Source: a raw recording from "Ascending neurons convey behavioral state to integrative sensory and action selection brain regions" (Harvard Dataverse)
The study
The authors image axons of ascending neurons, which run from the ventral nerve cord to the brain, by two-photon microscopy in adult female Drosophila tethered on a spherical treadmill, and compare their activity with behavior.

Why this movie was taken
It is one of 50 driver lines, each labeling different neurons; lines are not controls for each other. Top: side camera (grey), fly facing right, scale unknown. Bottom: simultaneous cross-section of the neck connective. SS25469 split-Gal4 drives OpGCaMP6f (cyan, calcium) and tdTomato (red, activity-independent); overlap looks whitish. White outlines and magenta numbers 0 and 1 are the authors' axon ROI marks and can hide signal. About 0.28 µm/pixel horizontally; vertical scale unknown. 300 frames at 30 frames/s, 0 to 9.97 s; the two-photon image updates only about 4.3 times/s. No CO2 puff is recorded. The excerpt is seconds 3-13 of a compressed 150 s video, picked automatically from the fluorescence traces, cropped and shrunk. It is not dF/F; speckle can mask small changes, and black margins are probably padding or motion correction.

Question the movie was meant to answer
What does the fly do, does fluorescence in the marked axons change, and is any change related in time to particular behaviors?

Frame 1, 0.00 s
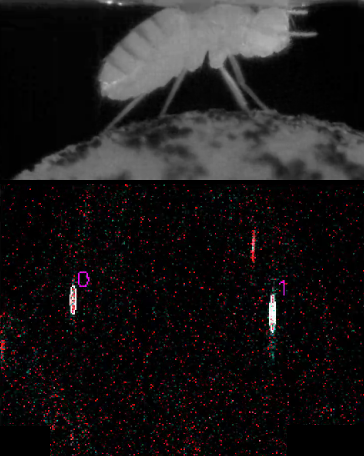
Ascending neurons have their cell bodies in the ventral nerve cord, the fly's equivalent of a spinal cord, and send axons through the neck connective to the brain. They can carry reports about leg movement, body posture or motor commands, so the brain can interpret its senses and choose the next action in light of what the body is doing. Here the SS25469 driver labels a sparse set of these cells, and the neck is imaged in cross-section, so each axon is cut across; the marked pair, one well to each side, is probably a left-right pair of the same cell type. When spikes open calcium channels in the axon, calcium binds OpGCaMP6f and its fluorescence rises, then decays over hundreds of milliseconds, while tdTomato shows only that the axon is in the imaging plane. The experiment asks which behavior, if any, drives that calcium.

The fly stands on its middle and hind legs and already has both forelegs raised, projecting in front of the head with neither on the ball. This posture fits head grooming, although one frame cannot show the strokes. Axon 1 shows strong overlap of both fluorophores, whereas axon 0 is thinner and more tdTomato-weighted, but the outlines cover much of both. This difference may reflect expression or focus rather than activity, so it serves only as a starting level.

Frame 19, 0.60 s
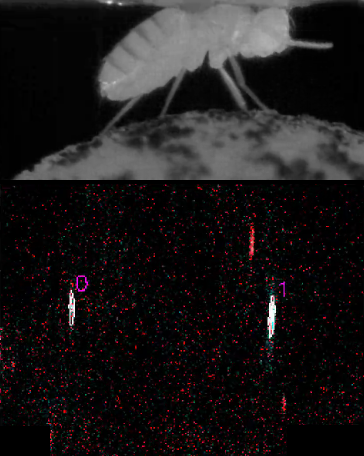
The fly is grooming the front of its body. Its middle and hind legs stay planted as a four-legged support, and the ball barely moves. Meanwhile the raised forelegs beat rhythmically: they reach ahead of the head, drop and withdraw upward over it about every 0.1 s, at 0.07, 0.17, 0.27, 0.40 and 0.50 s, before reaching forward again by 0.60 s. Either one or both forelegs show in front of the head during a stroke. Head or eye sweeping is most likely, with foreleg rubbing possible, though the side view does not resolve the contacts. A rhythm this regular probably comes from pattern-generating circuits in the ventral nerve cord.

Axon 1 keeps its strong OpGCaMP6f signal, including the halo around its outline, so its calcium may already be raised by ongoing foreleg movement. Axon 0 looks slightly less tdTomato-weighted by 0.40 s, but its outline narrows and covers most of it, so no rise can be claimed. Without a rest-to-grooming transition, the link to behavior remains untested.

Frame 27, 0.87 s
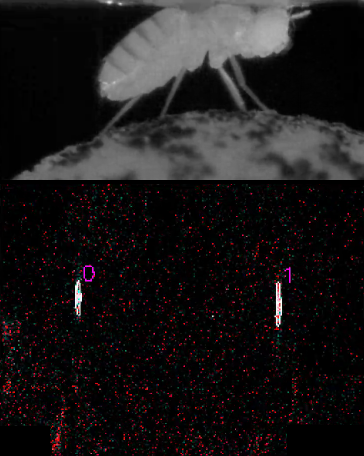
The fly keeps grooming its head, and the foreleg movement is rhythmic. The forelegs lift from level reach to a higher angle by 0.63 s, when two tips show, and withdraw by 0.67 s. The visible segment then extends, shortens by 0.77 s, extends again at 0.83 s and withdraws upward by 0.87 s, so strokes repeat in roughly a tenth of a second. Central circuits in the ventral nerve cord probably generate this rhythm, while the planted middle and hind legs still carry the body on a nearly still ball. From about 0.7 s usually only one foreleg reaches ahead of the head, so the legs' paths or target have probably changed.

The two axons now move in opposite directions although the strokes continue. Axon 1 loses OpGCaMP6f by 0.87 s while its tdTomato stays level, which favors falling calcium over loss of focus. Axon 0 becomes clearly richer in OpGCaMP6f by 0.87 s, but its tdTomato also increases, so part of that gain may be focal. Foreleg movement as such therefore does not hold axon 1's calcium high. With only two new neck images here, individual strokes cannot be matched to calcium.

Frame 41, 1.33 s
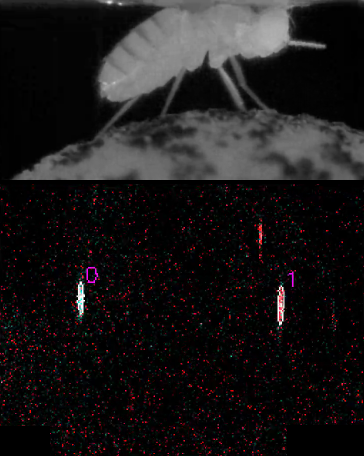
The fly keeps grooming its head at the same fast tempo. One foreleg usually reaches ahead of the head, level or slightly lowered, and withdraws upward about every 0.1 s, at 0.97, 1.07, 1.17 and about 1.28 s, before sweeping just below level again at 1.33 s. Such repeated extension and withdrawal fits a leg drawn over the head or antennae. In other work flies sweep and rub at about 5 to 7 Hz [PMC8694699], so this fly's roughly 9 Hz is fast. The ball stays almost still, so stance continues without walking.

The two axons do not share a calcium rise; they have exchanged states. Axon 1 is now tdTomato-weighted, its OpGCaMP6f down by more than a third since 0.40 s while its tdTomato is nearly unchanged. Axon 0 stays rich in OpGCaMP6f in both new neck images, present from 1.10 and 1.33 s, so with 0.87 s its gain spans three images and is probably real. Because the tempo is steady while the axons swap, stroke rate alone cannot set their calcium. Each cell may follow its own side, target or leg path, which this view cannot resolve.

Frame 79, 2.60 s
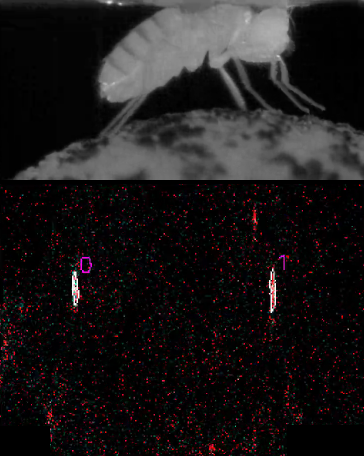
The fly ends its head grooming and moves into foreleg rubbing. Regular strokes stop at about 1.6 s, and both forelegs are held out ahead of the head until about 1.87 s. One swings down by 1.97 s, both are below the head by about 2.1 s, and they then come together, cross and slide past each other. One hind leg steps back beside its partner between about 2.37 and 2.43 s and stays there on a nearly still ball, so it probably improves the brace while the forelegs work. In other work, leg rubbing alternates with head sweeps and removes dust the legs have collected [PMC4136539].

The axons show no joint calcium rise across this switch. Axon 1 stays tdTomato-weighted. Axon 0 stays rich in OpGCaMP6f through 1.80 s, five neck images in all, then declines from 2.03 s as the forelegs drop and is lower by 2.27 to 2.50 s while its tdTomato holds. Its raised calcium therefore probably belonged to the head-grooming bout and is not maintained by rubbing, although other tdTomato-labelled structures show that the neck also shifts.

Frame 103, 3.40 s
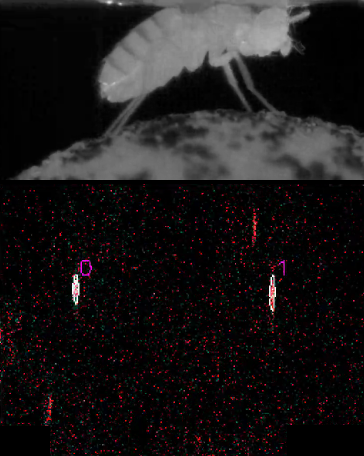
The fly keeps rubbing its forelegs together, then returns to head grooming. From 2.60 to 3.27 s the forelegs stay lowered as a close pair, coming together, crossing and sliding past each other. By 3.40 s both are back at the head, after a switch of about a tenth of a second. In other work, flies alternate these actions because leg rubbing removes debris collected by head sweeps [PMC4136539]. The hind legs remain nearly still and parallel, probably bracing the body while the ball stays almost still.

The marked axons show no sustained joint calcium rise during rubbing. Axon 1 stays tdTomato-weighted. Axon 0 keeps scattered OpGCaMP6f spots, most obvious around 2.73 to 2.87 s, but stays below its level during the first head-grooming bout. The latest neck image was already present at 3.27 s, before the forelegs appeared at the head, so any response to this switch is still untested.

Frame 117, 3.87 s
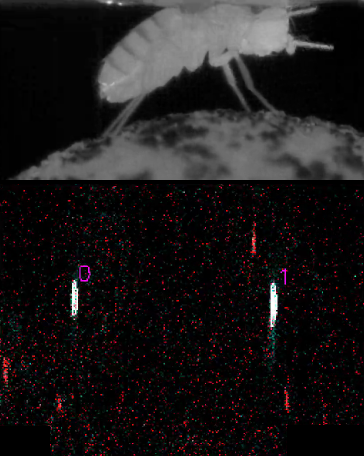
The fly resumes head grooming, and the marked axons now show their first convincing joint calcium rise. The forelegs reach ahead of the head by 3.47 s, sweep down by 3.57 s and withdraw over the head about every 0.1 s, at 3.50, 3.60, 3.70 and 3.80 s, then reach out again at 3.87 s, while the other legs stay planted and the ball almost still. Axon 1 fills with both signals and gains an OpGCaMP6f halo in the first neck image after the switch from rubbing, present from 3.43 s. By 3.70 s the halo is stronger, and axon 0 also looks richer in OpGCaMP6f.

Tissue shift cannot be excluded, but OpGCaMP6f in axon 1 nearly doubles while its tdTomato rises little, which favors calcium entry from spiking. In the first bout each axon was bright in turn; now axon 1 leads and axon 0 joins it within about 0.25 s. Head grooming therefore recurs as the setting in which these cells are active, but something beyond the stroke rhythm, such as side, target or force, probably decides which cell responds. Foreleg sensory feedback and a copy of the motor command would both fit, and one switch cannot separate them.

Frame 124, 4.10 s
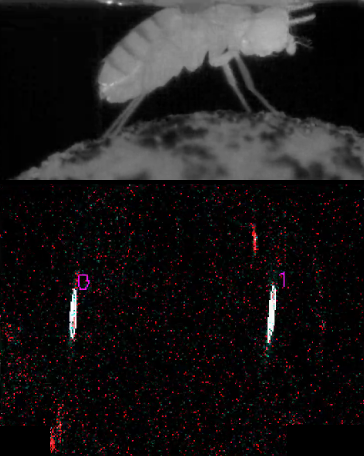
The fly keeps grooming its head at the tempo set at the restart. The foreleg reaching ahead at 3.87 s has left that position by 3.90 s, exposing the antenna beneath. The forelegs show as raised tips at 3.93 s, one reaches past the antenna again at 3.97 s, and both nearly vanish above the head at 4.00 s before extending by 4.07 s. Withdrawals about 0.1 s apart continue the same cycle, so the rhythm generator keeps its rate while the path of each stroke varies. A second foreleg now shows above the first, so both legs probably sweep. The other legs remain planted and the ball nearly still.

Both axons probably keep raised calcium, but the single new neck image does not show a further joint rise. Axon 0 fills more fully with both signals and keeps OpGCaMP6f-rich spots, while axon 1 stays filled but loses much of its halo. Because tdTomato contributes to the filling and the neck has shifted, axon 0's gain may be focal. Activity outlasting the restart would favor a response to the grooming bout over a brief signal at its onset.

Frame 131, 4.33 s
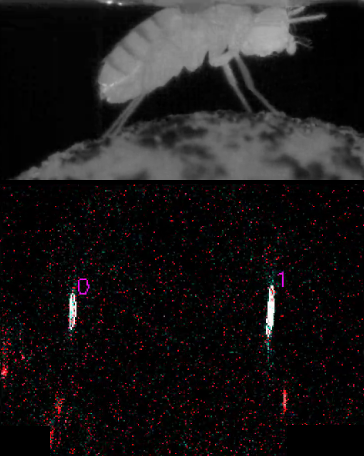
The fly continues head grooming with fast strokes in which the two forelegs separate. Both have nearly withdrawn above the head at 4.13 s and reach forward again by 4.17 s. At 4.20 s one is lower than the other, by 4.27 s both are high, at 4.30 s the lower one passes in front of the antenna, and by 4.33 s they are up again. The cycle of about 0.1 s is unchanged from the restart, so the two legs' paths are diverging without a change of tempo. The other legs still brace the body on a nearly still ball.

Axon 1 probably keeps raised calcium: it stays filled, and its OpGCaMP6f halo returns at both ends. Axon 0 looks smaller and less filled, so its gain at 4.10 s was probably focal, as the changing tdTomato-labelled structures suggest. The only new neck image was already present at 4.13 s, so it cannot report any response to the later strokes.

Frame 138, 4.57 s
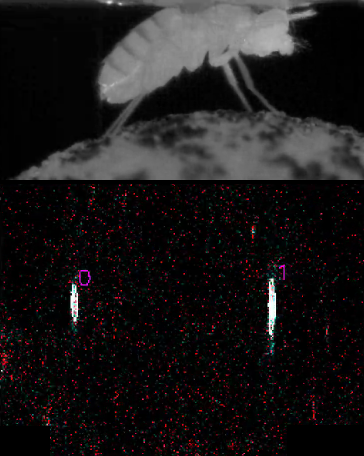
The fly sustains fast, two-legged head grooming, and both marked axons probably keep raised calcium about a second after the bout restarted. The forelegs reach ahead with one tip well below the other at 4.40 s, lift above the head by 4.47 s, extend again at 4.50 s, and withdraw upward by 4.57 s. This repeats the cycle of about 0.1 s while the other legs hold their stance and the ball barely moves.

In the one new neck image, present from 4.37 s, axon 1's OpGCaMP6f halo is stronger at its lower end, and axon 0 regains OpGCaMP6f-rich tips with little matching tdTomato. Axon 0's reduced look at 4.33 s was therefore probably focal, although the neck has shifted again and other labelled structures have changed. Because calcium signals decay within hundreds of milliseconds, this persistence suggests continued spiking during the bout rather than a brief onset burst, but the image predates the strokes seen from 4.40 s.

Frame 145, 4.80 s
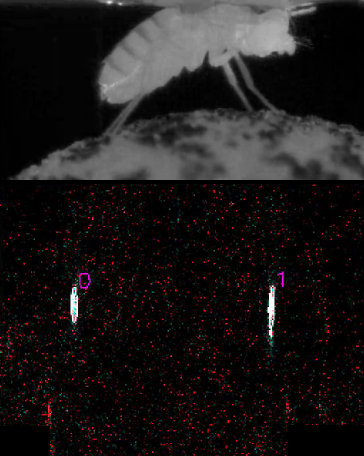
The fly keeps up fast head grooming, with its two forelegs partly out of step. They reach level at 4.60 s, and by 4.63 s one is already higher than the other. Both are high at 4.67 s, spread widely at 4.73 s with one angled down past the antenna, and withdrawn above the head by 4.77 s. This cycle of just over 0.1 s matches the preceding strokes, but the wide spread suggests that the leg circuits can vary each leg's path while keeping tempo. The planted legs still brace the body on an almost still ball.

The marked axons show no further joint calcium rise. In the only new neck image, present from 4.60 s, axon 1 stays filled but its lower OpGCaMP6f halo is dimmer and its outline narrower, while axon 0 changes little. Axon 1's calcium may be easing despite steady grooming, or the neck shift may have moved it slightly out of focus. Sustained activity remains plausible, but the image predates the wide-spread stroke and cannot test it.

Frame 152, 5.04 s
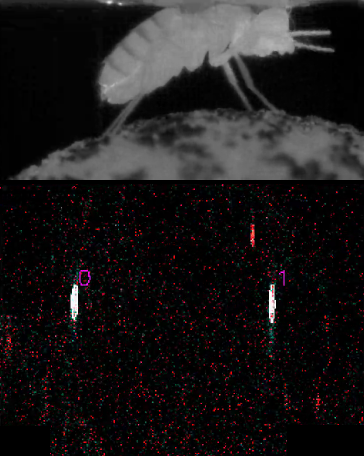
The fly holds its fast head grooming, and its forelegs repeatedly fall out of step and come back together. Both reach roughly level at 4.83 s, 4.93 s and 5.04 s. Between these moments they separate, with one high and the other extended lower at 4.87 s, and one raised while the other angles down below the antenna at 4.97 s. The wide separation at 4.73 s therefore recurs within the cycle of about 0.1 s, so each leg's circuit probably keeps a shared tempo but its own path. The other legs still brace the body on a nearly still ball.

The marked axons probably hold raised calcium without a new joint rise. In the one new neck image, present from 4.83 s, axon 0 looks fuller, and axon 1 keeps an OpGCaMP6f halo below its outline. That halo looks longer mainly because the outline is shorter. Inside the outline axon 1's OpGCaMP6f is slightly lower again while its tdTomato holds, so the easing suggested at 4.80 s may be continuing, though a tdTomato-labelled structure coming into view shows the neck has shifted again.

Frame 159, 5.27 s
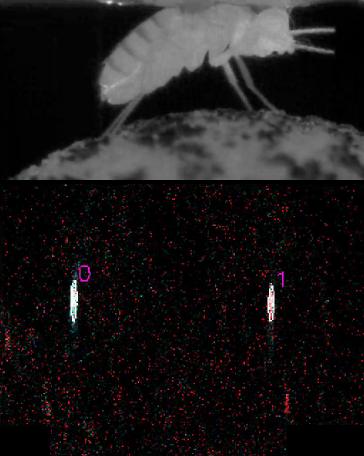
The fly continues fast head grooming, and its forelegs again alternate between separate and paired movement. At 5.07 s one is raised while the other angles below the antenna. Both are high by 5.10 s, reach forward close together at 5.14 s, separate again by 5.20 s, withdraw upward at 5.24 s and return to a roughly level reach at 5.27 s. Repeated convergence fits circuits that couple the two legs loosely, letting their paths differ without losing the bout's rhythm. The planted legs still brace the body on a nearly still ball.

The marked axons now differ instead of rising together. In the one new neck image, present from 5.07 s, axon 0 looks richer in OpGCaMP6f, whereas axon 1's OpGCaMP6f drops by nearly a fifth, exposing the tdTomato inside its outline. Axon 1's tdTomato itself is unchanged, so falling calcium fits better than loss of focus, although other tdTomato-labelled structures show some tissue shift. The first bout had the same order, with axon 1 bright before axon 0. The image predates most of these strokes and cannot tie the difference to either leg.

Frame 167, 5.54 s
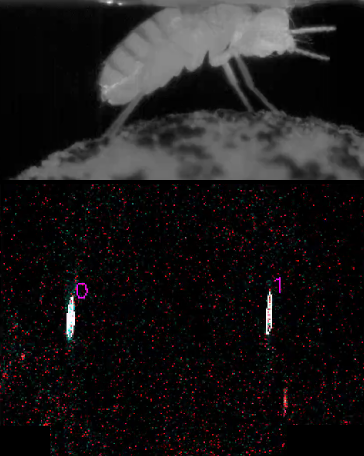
The fly maintains its fast head grooming, with its forelegs still loosely coupled. From a separated, level reach at 5.30 s they rise together by 5.37 s, extend close together by 5.40 s, withdraw high again by 5.50 s and spread by 5.54 s, one level and the other angled below the antenna. The two high positions are about 0.13 s apart, so the tempo holds for a bout now lasting about two seconds. The planted legs still brace the body on a nearly still ball.

The marked axons show no new joint calcium rise. Axon 0 stays rich in OpGCaMP6f in both new neck images, present from 5.30 and 5.54 s, which favors continued spiking. Axon 1 keeps tdTomato speckle inside its outline and only a faint OpGCaMP6f halo, so the difference seen at 5.27 s persists. It could reflect unequal activity, but both axons jump position by 5.54 s and another labelled structure fades, so unequal focus or outline coverage remains possible.

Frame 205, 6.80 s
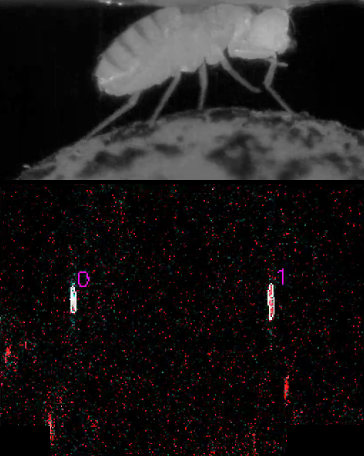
The fly ends its long head-grooming bout, brings its forelegs together below the head and then steps backward. Foreleg strokes continue at about 5.7 s, then one foreleg is held out ahead to 5.97 s. The forelegs drop below the head by 6.17 s and run close together in several frames to 6.33 s, which may be a short rub. The ball surface rolls toward the head briefly at 6.23 to 6.27 s, with planted feet travelling on it, and strongly at 6.47 to 6.60 s, about 0.6 body length in all, so the fly walks backward. By 6.60 s the legs are spread in a walking-like stance. The ball then slips slightly rearward by 6.80 s, with one middle leg apparently lifted, which fits a brief forward step or settling.

The axons lose calcium as grooming stops. Axon 0 is still at its richest in OpGCaMP6f at 5.77 s, falls by 6.00 to 6.23 s and remains only partly raised during stepping. Axon 1 brightens again in one neck image at 5.77 s, then becomes tdTomato-weighted by 6.23 s, with only a partial, single-image gain at 6.47 s, and again by 6.70 s. This supports grooming-linked spiking rather than a response to any leg movement, since stepping brings no sustained joint rise. The neck also shifts during stepping, so some of the decline may be focal.

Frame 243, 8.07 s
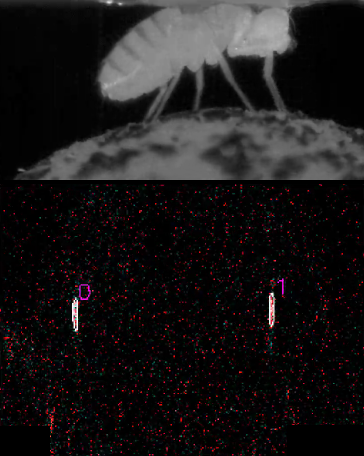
The fly stops stepping and settles into quiet standing by repositioning its legs one at a time. The lifted middle leg is back on the ball by 7.00 s, and by 7.24 s the trailing hind leg has moved up beside its partner. One foreleg stays free longer: it reaches ahead at 7.00 s, swings back beneath the thorax by 7.44 s, reaches out again at 7.64 s and is down beside the other foreleg by 7.87 s. The ball barely moves, so these are probably postural corrections rather than walking. They make settling the better reading of the small ball slip at 6.80 s.

The marked axons show no joint calcium rise. Axon 0 keeps OpGCaMP6f-rich spots to about 7.24 s, then becomes more tdTomato-weighted, while axon 1 stays tdTomato-weighted with only a faint OpGCaMP6f halo by 7.87 s. A single foreleg swinging in air therefore does not evidently recruit the pair, consistent with activity tied to head grooming. However, other tdTomato-labelled structures fade as the neck shifts, so part of axon 0's decline may be focal.

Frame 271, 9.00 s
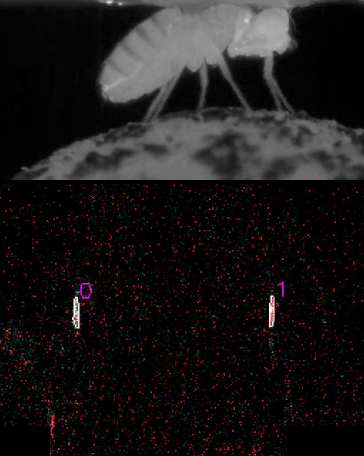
The fly now stands quietly, with all visible feet on the ball, giving the first clear resting period of nearly a second. One foreleg foot comes to rest slightly ahead of its partner by 8.24 s and the ball creeps slightly rearward, but no stepping or grooming follows. This is probably a small weight adjustment, with tonic motor output and leg-position feedback keeping the posture stable.

The marked axons show no sustained joint calcium rise across several new neck images. Axon 1 stays tdTomato-weighted with a faint OpGCaMP6f halo below it, while axon 0 shows only scattered OpGCaMP6f spots that vary between images. A faint halo at rest is therefore probably baseline calcium or background, so axon 1's similar halo at 5.27 to 5.54 s is not evidence of spiking. Its OpGCaMP6f inside the outline was higher then than now, however, so its calcium had probably not fully returned to rest. Supporting the body evidently does not strongly recruit this pair, and the contrast with both head-grooming bouts favors a link to that behavior, although focus still varies and this excerpt contains only one clear joint rise.

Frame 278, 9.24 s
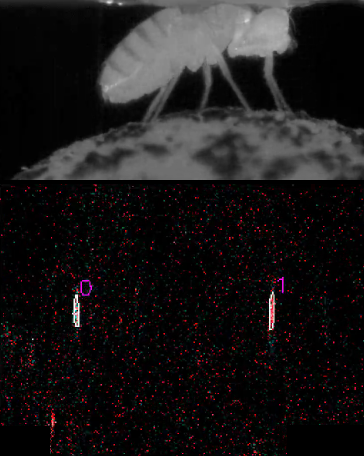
The fly keeps standing quietly, with all visible feet on a nearly still ball. The forelegs draw slightly closer together and the visible middle leg bends a little more, probably because leg-position feedback is trimming the motor output that holds the posture. No foreleg lifts toward the head.

The marked axons show no joint calcium rise. In the one new neck image, present from 9.04 s, axon 0 looks richer in OpGCaMP6f inside its outline, while axon 1 becomes more tdTomato-weighted and keeps only its faint resting halo below. Axon 0 could be firing a little spontaneously, but its narrow, largely covered profile makes a focal or sampling difference just as likely. Because this look can appear at rest, a single OpGCaMP6f-rich image of axon 0 is weak evidence of grooming-related spiking. The signal sustained over several images up to 5.97 s carries more weight, and quiet stance still fails to recruit the pair together.

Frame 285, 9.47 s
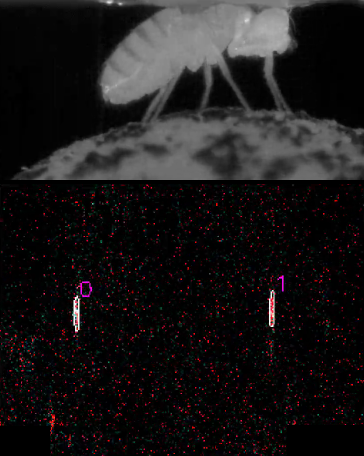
The fly remains in quiet stance, with every visible foot in place on a still ball and no foreleg lifting toward the head. The abdomen sits very slightly lower by 9.47 s, which may be a small postural or breathing-related movement but is too slight to count as a behavior.

The marked axons stay near their resting level. In the one new neck image, present from 9.27 s, axon 0 shows tdTomato mixed back in with OpGCaMP6f inside its outline, so its OpGCaMP6f-rich look at 9.24 s did not last. That favors sampling noise or focus over spontaneous firing, although a brief, small calcium event cannot be ruled out at this imaging rate. Axon 1 keeps its tdTomato-weighted profile, and its halo below is, if anything, fainter. Well over a second of standing has now passed without a joint rise, so holding posture alone does not evidently recruit this pair.

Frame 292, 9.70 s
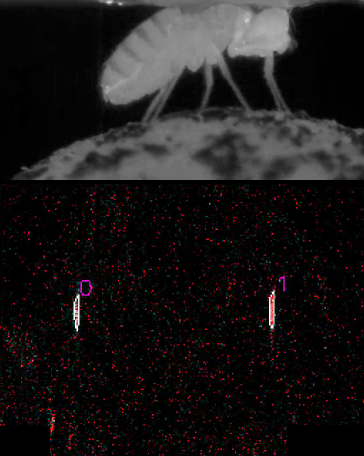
The fly stays in quiet stance: every visible foot keeps its place on a still ball, and neither head nor forelegs start a new movement. The abdomen also holds its position, so the slight lowering at 9.47 s did not develop into a behavior.

The marked axons remain near rest. In the one new neck image, present from 9.50 s, axon 0 stays about as tdTomato-weighted as at 9.47 s, so its richer look at 9.24 s has not returned, which further supports reading that look as sampling noise or focus. Axon 1 fills its outline more evenly, but mostly with tdTomato, and its halo below is fainter and mixed with tdTomato. Because tdTomato does not report calcium, this fuller profile probably reflects a small focal shift rather than spiking. The pair thus stays without a joint rise while the forelegs bear weight instead of grooming.

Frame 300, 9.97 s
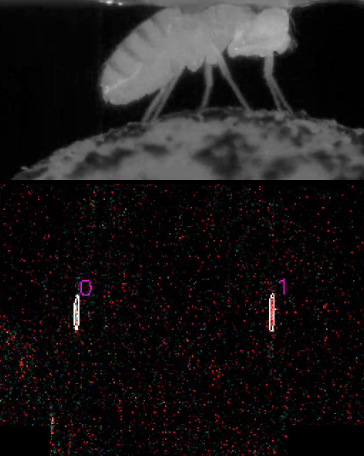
The fly ends the excerpt in quiet stance, with the ball still and neither foreleg raised toward the head. Its forelegs separate slightly near the ball, one foot ending a little ahead of its partner by 9.97 s. This is probably a small postural adjustment, and it is too small to call a step.

The marked axons stay near rest in both new neck images, present from 9.74 and 9.97 s. Axon 0 regains a few OpGCaMP6f spots mixed with tdTomato, while axon 1 remains tdTomato-weighted and its faint OpGCaMP6f halo below varies little. Such small differences are probably resting variation or focus rather than calcium changes.

Across the excerpt, raised calcium accompanied head grooming: in the first bout axon 1 was bright and then axon 0, in the second axon 1 rose with axon 0 and then faded before it, and signal declined around the end of each bout. Foreleg rubbing, stepping and standing produced no comparable sustained rise. A grooming-related report to the brain is plausible, but two bouts in one fly and the single clear joint rise leave the link unproven, and sensory feedback cannot be separated from a motor-command copy.

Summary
Ascending neurons carry information from the ventral nerve cord, which controls the legs, to the brain. Here, spiking in the marked axon pair should raise OpGCaMP6f fluorescence, while tdTomato shows only whether each axon is in focus. The fly grooms its head from 0 to about 1.6 s with strokes about every 0.1 s, braced on its middle and hind legs. Axon 1 is bright to 0.63 s and dims by 0.87 to 1.10 s, while axon 0 is bright from 0.87 to 1.80 s. The forelegs then drop and rub together from about 2.1 to 3.27 s; axon 1 stays low and axon 0 declines. Head grooming resumes by 3.40 s at the same tempo, and both axons look brighter by 3.70 s. Axon 1 fades from about 5.07 s, apart from one brighter image at 5.77 s, while axon 0 is richest from 5.07 to 5.77 s. Strokes end and the forelegs drop by 6.17 s, and the fly walks backward briefly, mainly at 6.47 to 6.60 s. It resettles its legs by 8.07 s and stands quietly to 9.97 s, with both axons near rest apart from brief, variable spots in axon 0.

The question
The movie answers partly. The fly grooms its head twice, rubs its forelegs, steps briefly and stands. Marked-axon fluorescence changes: each axon's OpGCaMP6f is raised during part of both head-grooming bouts and lower during rubbing and standing. Axon 1's tdTomato stays nearly constant across its swings, which favors calcium over focus; axon 0's tdTomato varies more. The clearest joint rise follows resumed head grooming, at 3.43 to 3.67 s, whereas rubbing, stepping and standing bring no comparable sustained rise. The link remains unproven: there are two bouts in one fly, the axons are not always active together, and axon 1 fades before each bout's strokes end. Focus shifts, covering outlines and slow neck imaging also prevent matching calcium to single strokes.

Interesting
1. The two axons are out of step within head grooming: in both bouts axon 1 is bright early and axon 0 later, overlapping for over a second in the second bout. Stroke tempo, about 9 Hz, is the same when either is bright, so rate alone does not explain the swap. The number of forelegs visible ahead of the head does not predict it either. Each cell could report a side, target or force. Confidence is moderate for the alternation and low for its cause; testing needs many bouts, three-dimensional leg and head tracking, faster imaging and ratios to tdTomato.

2. Foreleg rubbing recruits the pair less than head sweeping, although both move the forelegs. Head contact, foreleg elevation or a head-sweep command could be the relevant signal. Confidence is moderate for the contrast and low for its cause. Silencing foreleg or head mechanosensory neurons, or evoking sweeps optogenetically with contact prevented, would separate feedback from command.

3. The forelegs repeatedly separate and converge while keeping a cycle of about 0.1 s (4.80 to 5.54 s), which suggests loosely coupled leg circuits. Other work reports sweeps and rubs at about 5 to 7 Hz and argues for pattern-generator control [PMC8694699], so this fly is fast. Confidence is moderate. High-speed tracking of both legs could test the coupling.

